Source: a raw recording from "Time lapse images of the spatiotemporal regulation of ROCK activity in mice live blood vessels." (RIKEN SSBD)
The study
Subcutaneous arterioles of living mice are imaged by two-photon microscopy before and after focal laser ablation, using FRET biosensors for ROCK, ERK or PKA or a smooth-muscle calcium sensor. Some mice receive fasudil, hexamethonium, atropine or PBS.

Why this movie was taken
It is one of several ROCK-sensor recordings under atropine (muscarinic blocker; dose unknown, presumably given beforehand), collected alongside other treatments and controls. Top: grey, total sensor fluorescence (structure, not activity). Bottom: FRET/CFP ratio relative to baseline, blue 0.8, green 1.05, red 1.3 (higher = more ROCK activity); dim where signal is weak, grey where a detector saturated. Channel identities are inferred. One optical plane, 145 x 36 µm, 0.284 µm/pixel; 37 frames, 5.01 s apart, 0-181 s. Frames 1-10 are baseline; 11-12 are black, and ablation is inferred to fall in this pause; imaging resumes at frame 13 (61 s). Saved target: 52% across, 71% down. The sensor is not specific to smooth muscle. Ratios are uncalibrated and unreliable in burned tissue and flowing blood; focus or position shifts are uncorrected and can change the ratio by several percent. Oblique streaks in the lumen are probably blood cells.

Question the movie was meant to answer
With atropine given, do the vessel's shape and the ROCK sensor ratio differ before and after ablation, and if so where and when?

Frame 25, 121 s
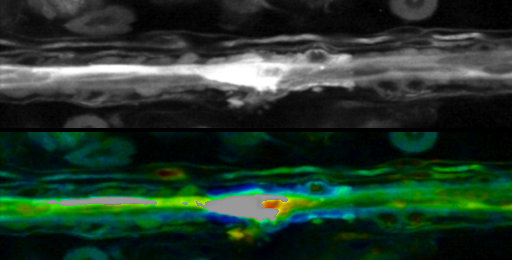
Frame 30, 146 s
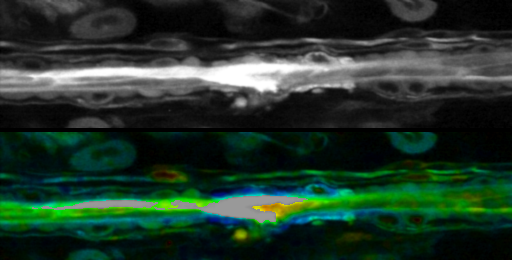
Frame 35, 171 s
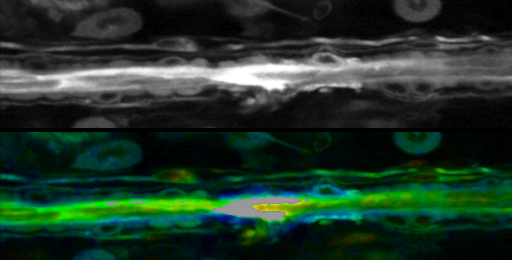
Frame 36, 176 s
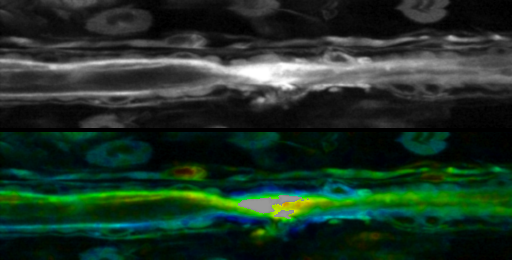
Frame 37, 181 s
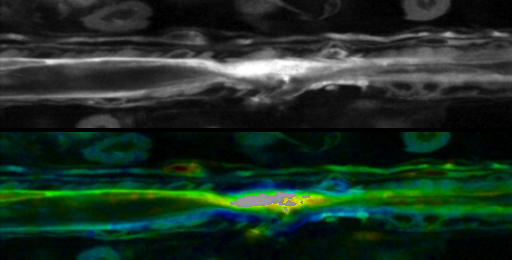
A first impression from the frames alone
The closed segment snaps open within one 5 s frame interval, up to the burn only. Seen: the segment is closed at 171 s, about 7-8 µm open at 176 s and about 9 µm at 181 s. It tapers shut at the injury, and nothing widens beforehand. Known: in other work, collapsed or strongly constricted small vessels can reopen abruptly above a critical opening pressure, because force needs fall once the folded lining parts. Inference: muscle force may have drifted down unseen until pressure crossed a threshold, so opening time would not report when muscle or ROCK began to relax. The fluid must enter from the far end, which suggests that end is pressurised, either by the feeding artery or by a collateral. No clear blood streaks are visible in the two open frames, so this could be a filled dead end without flow.

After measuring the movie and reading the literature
Clamped-shut artery pops open within five seconds
After a laser burn clamps a small mouse artery shut, the stretch on one side of the burn looks closed for almost two minutes and then opens between two pictures taken five seconds apart; three of five vessels measured made such a jump and two opened gradually.

First, what could not be tested. No z-stack, faster imaging, pressure or flow record exists, so the mechanism is untested. The only control opened lost the vessel from the plane, so nothing here is compared with undrugged mice. A claim that reopening is always step-like fails: 3 of 5 measurable vessels jump (9e, 7c, 10e) and 2 of 5 open gradually (11f, 8f).

What is seen in 9e is clear. Left of the burn no lumen is visible for 23 frames (61-171 s). At 176 s a dark channel about 6 µm wide is present, at 181 s about 7 µm, tapering shut at the burn. The lining spreads by 4.6 µm in that interval against a usual 0.6 µm. After alignment the right half is unchanged (0.976) while the left drops to 0.62. 

Could the recording have made it? Averaging and display could not produce a change confined to one side. Sampling every 5 s limits the claim to 'within one interval'; it may have been smooth within it. A single plane could hide a lumen above or below, and two landmarks match less well at opening, so I leave this rival at 5-10%.

Preceding change exists. The closed lining band in 9e broadens from about 3.4 to 6.5 µm, partly confounded by saturation. In 7c a narrow lumen reached 2.3 µm before the jump to 9.4. In 10e the left lumen jumped from 0 to 4.5 µm, narrowed to about 2.3, then jumped to 10.2, near baseline size.

The likeliest explanation is the known one: a spasm-closed vessel reopens when pressure exceeds wall force. Geometry alone may suffice in 9e: an outer increase of 2 µm predicts a lumen near 8 µm, so no instability is required. An upstream release is also live, especially in 10e. The left opens first or alone in 5 of 5, but direction could not be read from the blood streaks, so 'upstream' is inference.

The ROCK channel does not show hidden relaxation. Muscle-like pixels decline about 4% before opening, but surrounding stroma declines more, and the muscle-like ratio rises by 0.02 at opening.

The nearest paper I opened, PMC12941644, already describes threshold closing and reopening. What is left as new is a filmed, cell-resolved example beside a burn. The source paper was not found, so it may already show this.

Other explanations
1. Smooth relaxation amplified by geometry (about 25% as sole cause in 9e). With constant wall area an outer change of 13.9 to 16.0 µm predicts a lumen of about 7.9 µm from zero; 6.0 was measured. For: lining band broadens beforehand; two movies are gradual. Against: the lining jumps in 7c and 10e are far above their usual changes.
2. Sudden pressure delivery from upstream release, such as a proximal spasm or plug (about 15-20%). For: 10e narrows before its second jump, and bright material at its burn is gone at the jump frame. Against or missing: upstream is out of view, direction unreadable.
3. Plane change revealing a lumen already open above or below (about 5-10%). For: a section about 5 µm off centre could give the same band and outer widths; two landmarks match less well at frames 36-37. Against: only the left segment changes and adjacent structures remain identifiable. The deciding z-stack cannot be made.
4. Splice or display artefact: under 1%.

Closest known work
Nearest opened: PMC12941644 (passages), review of critical closing pressure: smooth muscle can 'snap the vessel shut' and reopening requires pressure above the threshold; cites Burton 1951 (not opened). Same: threshold, valve-like behaviour. Differs: conceptual and whole-bed. Left as new: only a filmed, cell-resolved example beside a burn.
PMC8395146 (opened, passages): pial microvasospasms before and 3 h after haemorrhage. Same: focal arteriolar spasm. Differs: no second-scale reopening in passages read.
PMC9481242 (opened, passages): optogenetic constriction stops flow for about 2 s, then recovery. Same: arteriole flow stops and returns in vivo. Differs: no burn, no one-sided reopening.
PMC7529456 (abstract only): muscle contraction buckles the inner layer and occludes the umbilical artery. Differs: no reopening.
PMC3908953 (opened, passages): small-artery model; nothing on closing or reopening in the passages found.

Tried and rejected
Cannot be run: z-stack, sub-5 s imaging, pressure, dye-labelled flow. Flow direction from baseline streaks: no readable direction. Automatic lumen width in 8f left failed after frame 25, and an alternative gave zeros although the open lumen is visible; its kinetics are read by eye. 11f frame 38 and alternating 8f baseline readings are measurement failures, and the 11f plane moves. Lumen brightness along the vessel did not show where fluid entered. The 2-3 µm right-side 'lumen' in 9e may be nuclei and is not trusted. My first draft attributed the 5.2 µm step in 10e to its second jump and said 7c and 10e changed little beforehand; both are corrected here.

